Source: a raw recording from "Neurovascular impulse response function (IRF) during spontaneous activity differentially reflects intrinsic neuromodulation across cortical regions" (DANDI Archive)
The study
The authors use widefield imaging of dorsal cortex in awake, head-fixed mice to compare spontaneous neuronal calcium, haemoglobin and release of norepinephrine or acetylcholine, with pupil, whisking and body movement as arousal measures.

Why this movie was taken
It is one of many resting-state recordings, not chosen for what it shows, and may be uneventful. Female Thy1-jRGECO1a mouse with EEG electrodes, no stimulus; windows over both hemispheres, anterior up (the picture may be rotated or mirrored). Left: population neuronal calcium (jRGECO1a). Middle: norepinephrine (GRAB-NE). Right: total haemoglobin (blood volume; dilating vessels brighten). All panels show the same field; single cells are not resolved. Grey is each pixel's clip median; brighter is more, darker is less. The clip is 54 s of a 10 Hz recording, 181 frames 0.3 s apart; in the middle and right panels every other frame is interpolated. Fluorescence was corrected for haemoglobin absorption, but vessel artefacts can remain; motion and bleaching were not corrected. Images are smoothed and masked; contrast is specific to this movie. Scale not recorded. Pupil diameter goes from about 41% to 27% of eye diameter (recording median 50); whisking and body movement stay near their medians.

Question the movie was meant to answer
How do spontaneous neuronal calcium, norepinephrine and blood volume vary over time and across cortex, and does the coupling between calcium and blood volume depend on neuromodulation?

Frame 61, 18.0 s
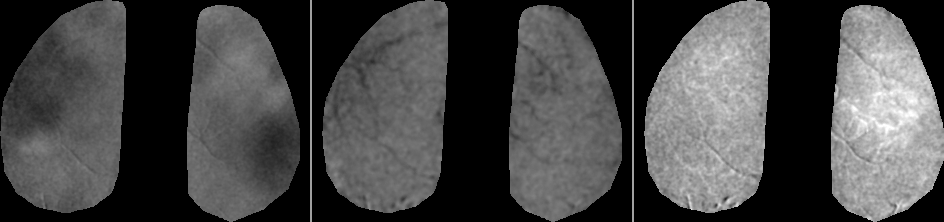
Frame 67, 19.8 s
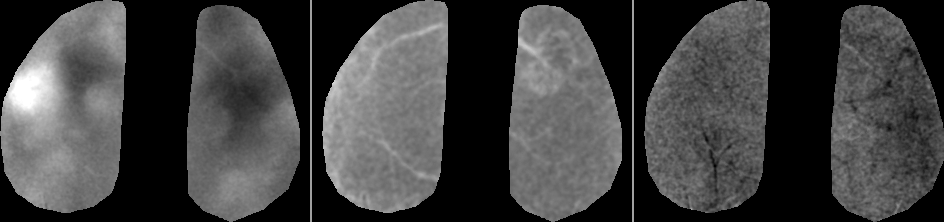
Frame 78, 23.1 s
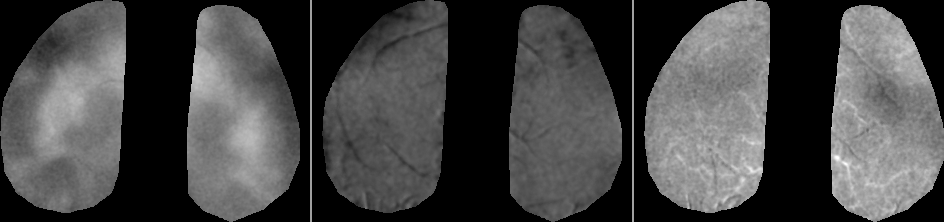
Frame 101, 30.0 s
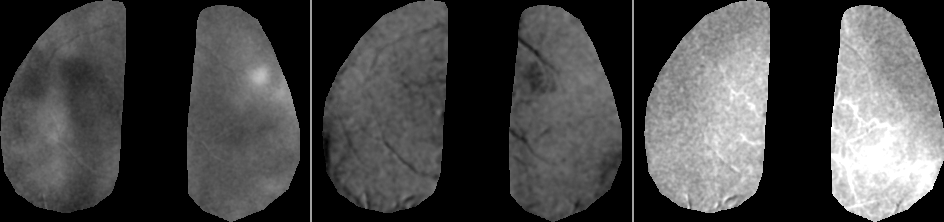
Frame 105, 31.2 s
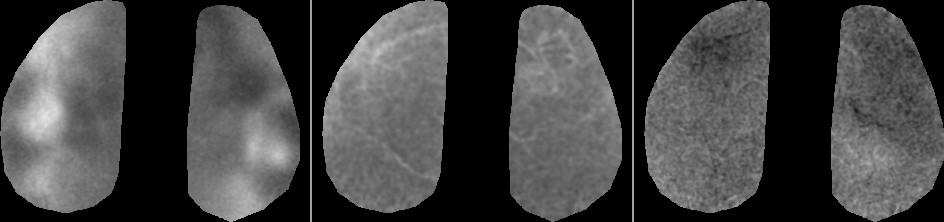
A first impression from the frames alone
Similar intense neuronal surges at one site draw little blood early and a strong filling later. Seen: mid-lateral cortex of the same hemisphere fires intensely at 16.8 s and 39.9 s. After the first surge this territory gains little blood by 18.0 s, and the fullest branches lie in the opposite hemisphere. After the second, a branching network at or just behind the site fills by 40.8-41.4 s. GRAB-NE is lower and the pupil trend is toward constriction by then. Inference: falling norepinephrine may remove a brake on arteriole dilation, which is the coupling change the study looks for. Alternatives are that the second surge lasted longer and extended farther posteriorly, that the shared blood swing was in a different phase, or that the display saturates and hides different surge sizes. Two events cannot separate these.

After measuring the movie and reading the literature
Longer brain activity, not less norepinephrine, fills vessels
Two bursts of brain activity looked alike at their peaks, but the second, which was followed by more blood, lasted far longer, and that alone predicts most of the local difference in this one pair of bursts.

What could not be tested comes first. No surge at this site with surge 2's integrated calcium occurs at high norepinephrine, and the full recording, unclipped values and receptor blockade were unavailable. Cause is inferred from prediction, for one pair of surges.

The first reader saw two strong calcium surges at one site, little blood after the first and a bright vascular network after the second, and wondered whether falling norepinephrine released a brake on arterioles.

The blood contrast is real: 0.52 uM at 18.0 s against 2.04 uM at 41.4 s, and it survives subtraction of the field mean. The rest of cortex rose alike after both (0.86 and 0.82 uM).

The surges were not alike. Their peaks matched, which is what stills show, but the first collapsed within 0.6 s while the second re-fired for over 2 s, giving about four times the calcium over 2.4 s. Clipping (62% of core pixels) makes this a lower bound.

A local impulse response trained without either event predicts an almost flat trace after the first and a peak of 0.96 uM after the second; 0.90 was observed. At matched peak, long surges drew more local blood than short ones in 5 of 5 calcium movies, beyond a shift null in 4 of 5. Without surge 2 the effect here is unchanged (0.40 uM).

Measurements against this reading: the first surge drew somewhat less than predicted, with gain at the 4th percentile of windows; tile surges at 39-42 s drew more blood per unit calcium than elsewhere (0.167 against 0.08-0.11); a fit to the core alone under-predicted the second, and raw fits failed. A modest gain difference therefore remains.

Norepinephrine is at most a modifier. It and pupil were lower before surge 2. Gain tracks the sensor in both runs of this mouse (-0.70, -0.78), but in this movie not beyond block shifts, not in three other mice, and a calcium-by-norepinephrine term adds nothing held out. The deep sensor fall follows the surge together with the blood rise and is vessel-shaped, so haemoglobin residue may contribute, though the mutant-sensor movie did not show the inverse relation.

Could processing produce it? Clipping and still-frame excerpting produced the look of similar surges. Field-mean subtraction shifts levels, but the raw contrast exists without it. Interpolation leaves few true blood samples.

Blood following neural events as a roughly linear convolution is described in awake mice (PMC10592480). Nothing is left as new except that this pair obeys it.

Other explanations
1. Falling norepinephrine lifts a vascular brake (about 7% as main cause; 30% as a small modifier). FOR: lower GRAB and pupil before surge 2; surge-1 gain low (4th percentile); block gain vs GRAB r -0.70 here and -0.78 in the same mouse's other run. AGAINST: in this movie 1 of 7 block shifts is more extreme (-0.76), three other mice give -0.17, -0.14 and +0.23, and a calcium x GRAB term does not raise held-out R2 (0.506 vs 0.506, beta -0.05). Low-GRAB windows 36-39 and 42-54 s have ordinary blood per calcium (0.082, 0.103). Among 13 core surges NE does not track local gain (r -0.08).
2. Shared blood swing in a different phase (about 13% as main cause). It affects the raw traces: starting levels differ by about 0.4 uM. AGAINST: the rest of cortex rose alike after both (0.86 vs 0.82 uM) and the contrast survives its removal. The origin of the shared swing was not explained by my calcium fits.
3. The late GRAB dip is residual haemoglobin absorption (about 50% that it contributes substantially). FOR: simultaneous inverse of HbT (change r -0.76), vessel-shaped, larger in the core; local GRAB falls after long surges by 0.44% here, 0.52% in the sister run. AGAINST: mutant-sensor movie shows change r +0.11, and high-passed spatial r is +0.39. Real NE decline stays possible.
4. Display clipping: present, hides the true size of surge 2, so integrated calcium is a lower bound.

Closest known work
Nearest opened: PMC10592480 (passages only): awake-mouse widefield calcium and HbT; neural events are followed by HbT rises in almost all regions, described as mathematically consistent with linear convolution by a gamma-shaped response. Same rule; it has no NE sensor, and I saw no peak-matched duration test in those passages. Left as new: only that this pair of surges follows the known rule.
Source record, dandiset 001543 (abstract): same data; whole-recording models with NE rather than a surge pair.
PMC4922613 (opened): local and pupil-linked global blood components in awake mouse cortex; same separation; visual stimuli, no calcium or NE.
PMC7758068 (opened, passages): larger blood volume swings in sleep and higher neural-blood coherence in NREM; similar direction to low arousal; no NE imaging.
PMC11785022 (opened, passages): blood volume and calcium in 5 s whisker stimulation; evoked, not spontaneous.
PMC11177117 (opened, passages): widefield system with haemoglobin correction of a green sensor.
PMC11209646 (not opened): arousal relates differently to voltage and haemodynamics.

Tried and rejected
Raw impulse responses: kernels negative at lag 0, sums changing sign between segments, failed for surge 2. Core-only local fit: under-predicted surge 2; the shared fit from 146 tiles did not. Per-frame gain against NE or pupil: -0.15, -0.14; spatial r of fit with NE -0.38. NE in the core-surge list: -0.08; the 0.86 with integrated calcium there leans on surge 2. Block gain-NE in this movie: not beyond block shifts. Could not be run: the full 10 Hz, 10 min recording, unclipped values, receptor blockade, and a surge matched for integral at this site at high GRAB (surge 2 alone held all top 12 local 2.4 s windows). So equal-calcium surges at high and low NE at this site remain untested.

